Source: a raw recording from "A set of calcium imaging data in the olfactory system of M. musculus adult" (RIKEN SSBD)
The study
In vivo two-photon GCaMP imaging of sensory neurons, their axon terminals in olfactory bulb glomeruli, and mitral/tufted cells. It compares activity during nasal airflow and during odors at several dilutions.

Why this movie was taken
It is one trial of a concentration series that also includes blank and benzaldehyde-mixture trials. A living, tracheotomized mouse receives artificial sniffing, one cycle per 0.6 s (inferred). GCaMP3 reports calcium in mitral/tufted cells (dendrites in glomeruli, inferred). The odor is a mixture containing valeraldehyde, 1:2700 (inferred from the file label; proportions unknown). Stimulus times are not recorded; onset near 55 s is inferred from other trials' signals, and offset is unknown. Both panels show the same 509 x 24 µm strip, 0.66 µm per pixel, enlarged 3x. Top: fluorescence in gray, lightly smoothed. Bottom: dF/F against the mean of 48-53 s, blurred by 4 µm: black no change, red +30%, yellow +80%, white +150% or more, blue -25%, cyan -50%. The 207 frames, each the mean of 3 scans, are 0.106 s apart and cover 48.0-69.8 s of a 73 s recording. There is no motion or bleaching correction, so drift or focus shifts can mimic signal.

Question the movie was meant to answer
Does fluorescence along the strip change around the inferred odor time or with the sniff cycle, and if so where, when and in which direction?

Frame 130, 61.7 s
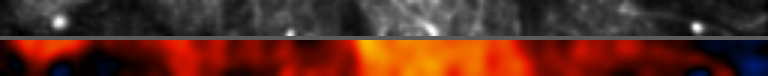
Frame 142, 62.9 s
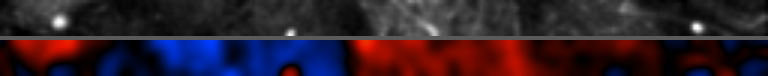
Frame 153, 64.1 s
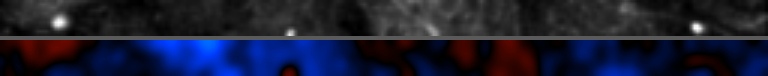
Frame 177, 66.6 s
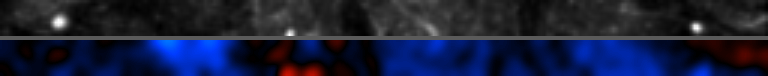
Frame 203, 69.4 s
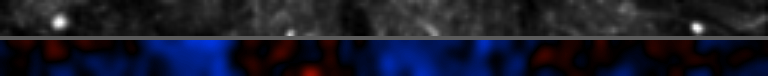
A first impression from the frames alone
The strongest responder falls below baseline and stays suppressed for about 8 s while its neighbour recovers. Seen: tufts at about 75-120% during odor collapse at 61.3-61.7 s, are about 16% below their mean by 62.9 s and about 20% below by 64.1 s, and show no clear sniff rises. They are still 11-14% low at 69.8 s. The adjacent neighbour is cycling around its mean from 66.6 s. The notes report that this glomerulus ends near its mean in the no-odor trial. Inference: a local, activity-dependent loss of airflow drive, through adapted axons, after-hyperpolarisation or lasting inhibition. The loss of sniff modulation, and not only of mean level, points to gated input.

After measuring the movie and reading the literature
Odor-driven glomeruli lose their sniff-by-sniff airflow signal afterwards
In one mouse, some odor-processing units of the brain fell silent for seconds after a strong response to a smell, dropping below resting level and ignoring the airflow of each sniff, while neighbours kept following every sniff.

Tests that could not be run come first: axon-terminal imaging, blocked inhibition, recorded stimulus times and axial motion. So the cause is inferred; the silence itself is seen.

A glomerulus in the olfactory bulb can rise and fall with every sniff even in clean air, because airflow drives some receptor neurons. Does the strongest responder to a dilute valeraldehyde mixture fall below rest afterwards and lose that rhythm?

It does. G1 falls from +81% at 61 s to -21.0% at 65.4 s and is still -13.5% at 69.4 s. Its sniff amplitude drops from 4.4% to 0.06%. The gray panel and both halves of the glomerulus agree. Other glomeruli keep cycling in the same frames, so airflow had not stopped. In-plane shifts cannot explain it, and averaging or blurring would not silence one glomerulus alone.

It repeats: G1 in 4 of 4 odor trials, G2 in 4 of 4, G4 in 1 of 4, G3 and G0 in none; 9 of 20 glomerulus-trials, against 0 of 5 in the blank and 0 of 1880 overlapping control windows. All come from one mouse.

Two parts of the first reading change. The neighbour G2 is silenced too, for about 4 s. And response strength is only a partial guide: silenced cases had larger peaks (AUC 0.82) but not larger mean responses (0.43), and G3 reached +139% without silence.

In the three stronger trials G1 and G2 go silent while the odor is probably still on. At 1:900, G2 then bursts in sniff rhythm at about 62-65.5 s and falls silent again, as expected if receptor neurons escape depolarization block when odor clears. That is one event.

Several results count against a simple input-block story. In this movie G1 stayed strongly modulated throughout odor, so its silence looks like an after-effect, not a continued block. Recovery follows dose for G2 but not G1, whose floor was deepest at the weakest dose. In the benzaldehyde trial G1 regained rhythm while its mean was still -11.5%. I put loss of receptor input at about 55%, lasting inhibition at 25%.

The nearest paper opened, PMC8059884, shows M/T suppression usually mirroring reduced glutamate, up to 0.5 s after odor. Peripheral habituation is also known (PMC4585128). What seems left is seconds of lost airflow rhythm in selected glomeruli after a short odor. The likely source paper and Lecoq 2009 could not be opened, so novelty is uncertain. The decisive test is to image axon terminals and tufts together across a graded odor series with longer recovery.

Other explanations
1. Lasting intraglomerular or lateral inhibition of tufts, 25%. For: can be glomerulus-specific; (d) above, rhythm back while the mean is low, fits residual inhibition; release could give the 1:900 rebound. Against: rhythm is abolished rather than reduced; PMC8059884 found M/T suppression nearly always accompanied by less glutamate. Not testable here.
2. Intrinsic after-hyperpolarization of mitral/tufted cells, 10%. For: follows firing, and fits (a) and (d). Against: G2 burst out of silence at 1:900; G3 fired as much without it.
3. Receptor-level inhibition by residual odor or a mixture component, 8%. For: would remove tonic and airflow activity. Against: G1 and G2 do it in both mixtures; but contents are unknown and may be shared.
4. Drift, focus, bleaching, baseline or display, 2%. Against: flat blank, rhythm kept in the same frames, shift simulation, gray panel and ROI halves agree. Axial motion not measured.
5. Loss of airflow: excluded for the field, since G0, G3 and G4 keep modulation.

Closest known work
Nearest opened: PMC8059884, glutamate and calcium imaged together in M/T glomeruli. Same: concentration-dependent adaptation, and M/T suppression matched by reduced glutamate, with receptor-neuron adaptation offered as one cause. Differs: its suppression window ends 0.5 s after odor; passages read do not describe seconds of lost airflow modulation. What is left as new is that loss after the odor, and the silent-burst-silent sequence (1 event).
PMC4585128 (opened): after a 30-s odor, responses to odor stay reduced for minutes, attributed to the periphery. Differs: tests later odor pulses, not the ongoing airflow signal.
PMC13116878 (opened): basal glomerular activity is partly airflow-driven. Differs: no short odor after-effect in passages read.
PMC6045664 (opened): Ano2 limits strong odor responses in receptor axons and mentions after-hyperpolarization. Differs: no airflow or post-odor silence in passages read.
PMC7335155, PMC5719977, PMC6597857, PMC5890244, PMC9352350: opened, passages only; none describes this.
Not available: Lecoq et al. 2009 (PMC6666444), by title the closest on mechanism; Patterson et al. 2013 (PMC3761593), odor afterimages.

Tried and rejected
Rejected: in-plane motion (at most 9% against -46% gray); bleaching (blank G1 -2.0%); frozen frames, saturation; modulation riding unchanged on a lower offset (ratio 0.00); airflow stopping; neighbour unaffected.
My own earlier claims narrowed: 'response size does not predict silencing' is too strong, since initial peak partly does (AUC 0.82) and mean response does not (0.43); 'recovery follows dose' holds for G2 only.
Could the processing have made it? Three-scan averaging and the 4 um blur act alike on all frames and cannot remove a rhythm from one glomerulus only; 9.4 frames/s samples 1.67 Hz adequately. The 48-53 s baseline sets the size of the deficit but not the loss of rhythm. Uncorrected detector offset, if positive, makes dF/F smaller than true. The excerpt ends at 69.8 s and hides full recovery.
Not runnable: axon imaging, stimulus timing, residual odor, axial motion, pharmacology.

